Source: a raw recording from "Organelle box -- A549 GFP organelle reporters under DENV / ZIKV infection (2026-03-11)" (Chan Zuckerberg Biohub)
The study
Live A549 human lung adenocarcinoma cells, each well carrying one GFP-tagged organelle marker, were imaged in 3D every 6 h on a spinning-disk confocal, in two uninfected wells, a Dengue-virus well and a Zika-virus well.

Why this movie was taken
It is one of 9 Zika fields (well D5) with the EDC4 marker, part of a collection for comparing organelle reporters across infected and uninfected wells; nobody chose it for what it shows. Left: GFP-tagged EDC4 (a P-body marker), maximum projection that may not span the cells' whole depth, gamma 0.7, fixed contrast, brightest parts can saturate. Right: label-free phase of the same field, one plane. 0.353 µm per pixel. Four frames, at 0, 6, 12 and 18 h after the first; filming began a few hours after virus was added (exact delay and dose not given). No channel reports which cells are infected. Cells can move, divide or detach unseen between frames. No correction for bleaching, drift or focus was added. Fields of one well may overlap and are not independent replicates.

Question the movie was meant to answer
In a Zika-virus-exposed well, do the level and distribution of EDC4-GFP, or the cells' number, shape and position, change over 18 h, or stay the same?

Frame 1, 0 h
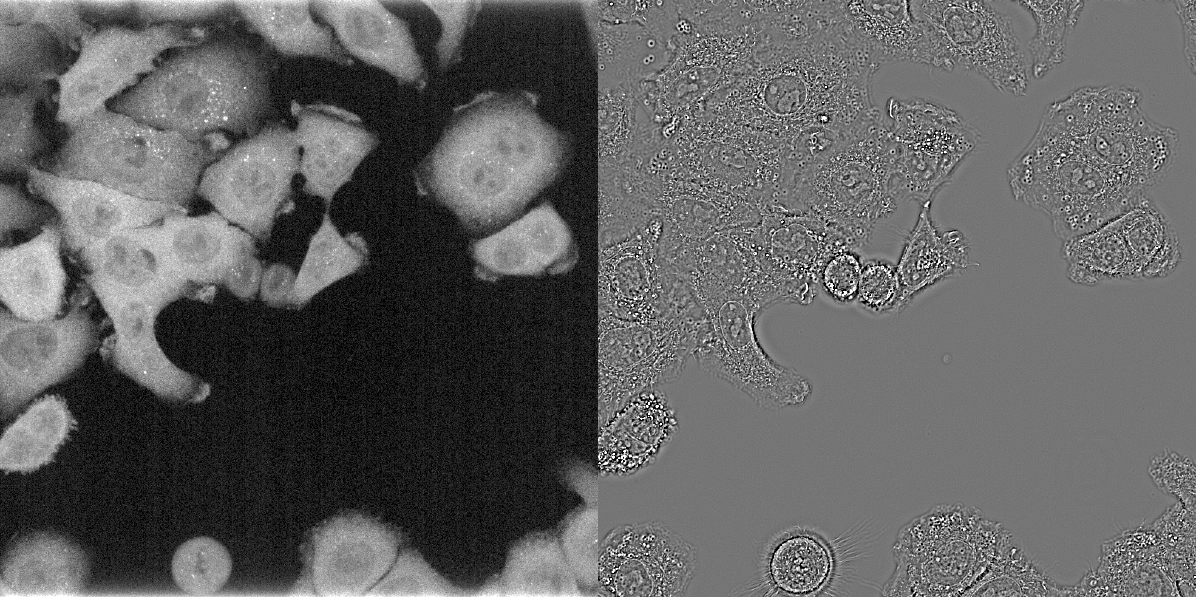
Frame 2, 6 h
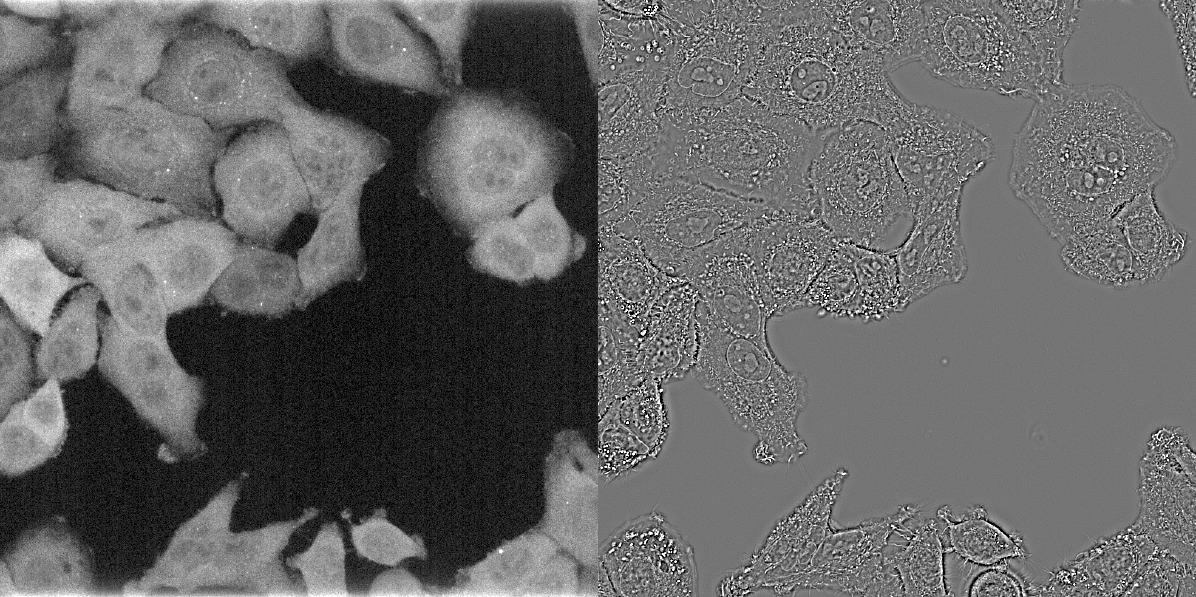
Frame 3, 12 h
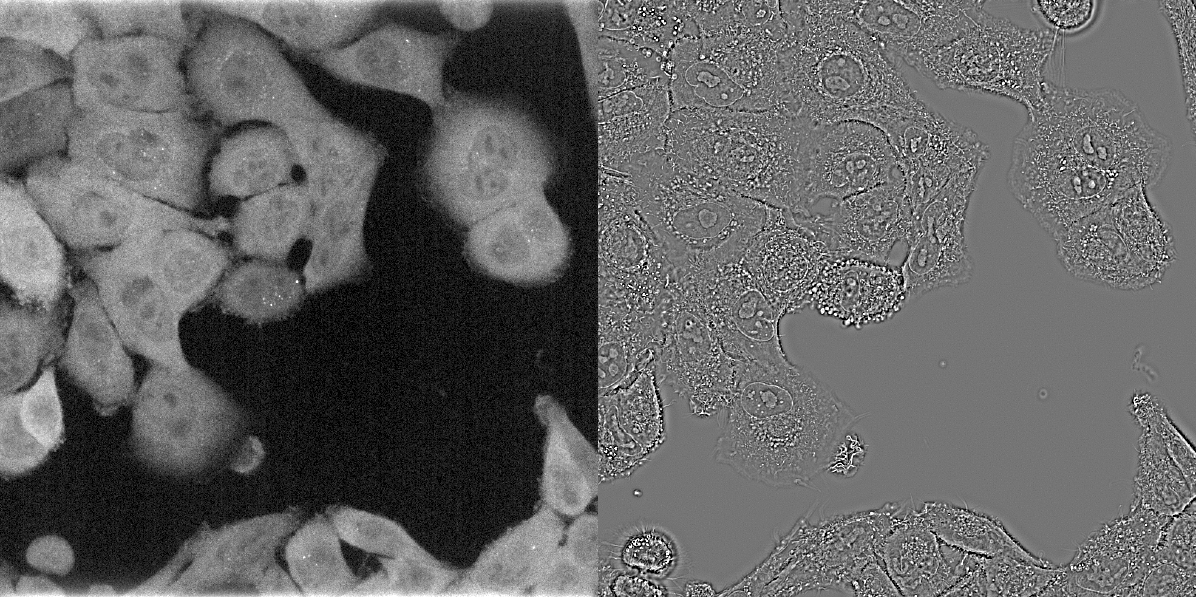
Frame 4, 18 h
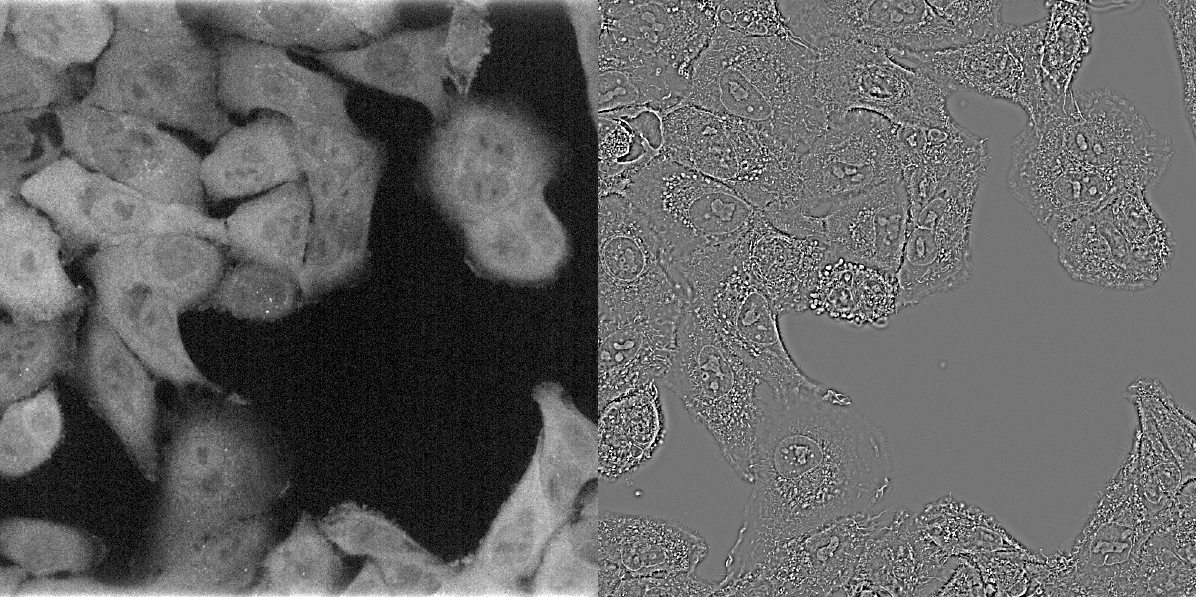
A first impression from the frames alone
One cell compacts beside large, rounded, EDC4-poor spaces, probably vacuoles. The cell is flat at 12 h. At 18 h it is a compact granular mass bordered by crisp-edged EDC4-poor spaces, while its neighbours stay spread. EDC4-containing cytoplasm surrounds and divides the spaces, which favours vacuoles over gaps. Zika induces ER-derived vacuoles in other work (PMC6971992). Two other Zika fields had vacuolated cells at 18 h and three uninfected fields showed none. This cell's infection status is unknown and the onset falls within one 6 h gap.

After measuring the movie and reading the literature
Zika-exposed lung cell shrinks beside vacuole-like spaces
In a well given Zika virus, one flat lung cell drew in within six hours beside a large fluid-looking space that is probably a vacuole; all four Zika fields examined (one well) held such cells at 18 h and two uninfected fields held none, but whether the cells were infected was not tested.

Infection, closure in depth and membrane origin could not be tested with these files, so the cause stays open. Dengue fields were not opened, so nothing here is specific to Zika.

A549 cells were filmed every 6 h with EDC4-GFP, whose diffuse signal outlines cytoplasm, and label-free phase. The change flagged by the reader is real. One left-edge cell, flat at 12 h, is at 18 h a compact granular mass at the image edge beside a smooth, bright-rimmed space in phase that coincides with a dark hole in GFP, roughly 115-135 µm². The cytoplasmic tongue does not completely divide it in the GFP projection: the lobes join above its tip.

Vacuole or gap? The phase rim favours a vacuole: 52, against a median of 19 for dark holes in the frame and at most 42 in eight uninfected frames. GFP in the lobes is above four clear gaps. Other measurements do not help: covered gaps in the same frame are equally grey, interior phase is gap-like, a phase-only detector missed the lumen, and no host rim is resolved where the right lobe meets its neighbour. A projection could make an open gap look enclosed, though it could not create a dark lumen, and single-plane phase shows the same outline. I put a vacuole at 80%.

Repetition is the main support. Vacuolated cells occur at 18 h in 3 of 3 other Zika fields opened and 0 of 2 uninfected fields. In a shuffled, partly blind montage I scored as vacuoles 0 of 28 Zika holes at 0-6 h, 2 of 13 at 12 h and 14 of 34 at 18 h, against 0 of 14 uninfected, of which 6 were at 18 h. The time-matched comparison, 14 of 34 against 0 of 6, gives p about 0.06 by hand, overstated because several holes share a cell. I opened 4 of 9 Zika fields, counting this one, all from one well, and 2 of 17 uninfected fields. The association is consistent but not replicated by well.

Zika-induced vacuolation is established. The nearest paper opened, a review, describes ER-derived vacuoles and paraptosis-like death; vacuoles are also reported in neural progenitors and myoblasts. Keyword reading of three A549 papers returned none, and the original EMBO J study could not be read. What is left as new is the setting: live A549 cells, an EDC4 reporter and the 12-18 h window. Macropinosomes, which can swell in A549 under a drug (abstract), and engulfment remain possible. The record reports no result.

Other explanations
1. Retraction gap: an extracellular space opened by contraction and roofed or bridged by neighbours, about 15%. For: the space lies at the old junction, a narrow gap was there at 12 h, the lobes connect, interior phase is gap-like and GFP overlaps covered gaps. Against: rim score 52 against median 19, and an EDC4 band on several sides. Values shown, choice inferred; needs the z-stack.
2. Vacuoles, but not caused by Zika in this cell (macropinosomes, stress, a difference between wells, or engulfment of a dying neighbour), about 15%. For: no antigen or organelle marker, and one Zika well. Against: 4 of 4 Zika fields, 0 of 2 uninfected.
3. Projection, focus or display artefact, under 5%. A maximum projection can hide a hole or make an open gap look enclosed by joining edges at different heights, but cannot create a dark lumen; the single-plane phase image shows the same outline. Gamma does not change outlines.

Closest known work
Nearest opened: PMC6971992, a review which, citing Monel 2017 (EMBO J), describes extensive ER-derived vacuoles seen by time-lapse and electron microscopy in Zika-infected cells, ending in paraptosis-like death. Same: large vacuoles in Zika cultures. Differs: infection and ER origin established there. Left as new: only the setting, live A549 cells with an EDC4 reporter, and the timing within 18 h of filming.
Monel 2017 itself (PMC5470047): not in the open collection, not read.
PMC9555206 (opened): vacuoles in 217 of 247 (88%) Zika-infected neural progenitors; says the earlier report was in HeLa, fibroblasts and astrocytes. Differs: cell type and readout.
PMC7508361 (opened): paraptosis-like vacuolization in Zika-infected myoblasts, by electron microscopy at 48 h. Differs: cell type, timing.
PMC13288479 (opened): A549 with Zika; asymmetric perinuclear replication vesicles in about 80% of infected cells at 24 h. Same cell line; no giant vacuoles in passages read.
PMC7349056 (opened): A549 with Zika; no match for the search words.
PMC8038490 (opened): A549 with Zika; ER stress and CHOP; no vacuole passage returned.
PMC9267113 (abstract only): jaspine B causes methuosis-type vacuoles in A549, which supports a rival origin.

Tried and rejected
GFP darkness alone does not separate vacuoles from covered gaps. Interior phase does not separate them either. A phase-only ringed-lumen detector was noisy: 17 hits in ZIKV_3 at 18 h, but 4 in the main field, none of them the large lumen, 2 in ZIKV_0 despite visible vacuoles, and 0 and 4 in the two uninfected fields; not relied on. 'Fully divided by cytoplasm' rejected for the GFP projection. The blebby cell at upper right of the main field was not convincing as a second vacuolated cell, so the main field has 1. The fraction of all cells was not measured.

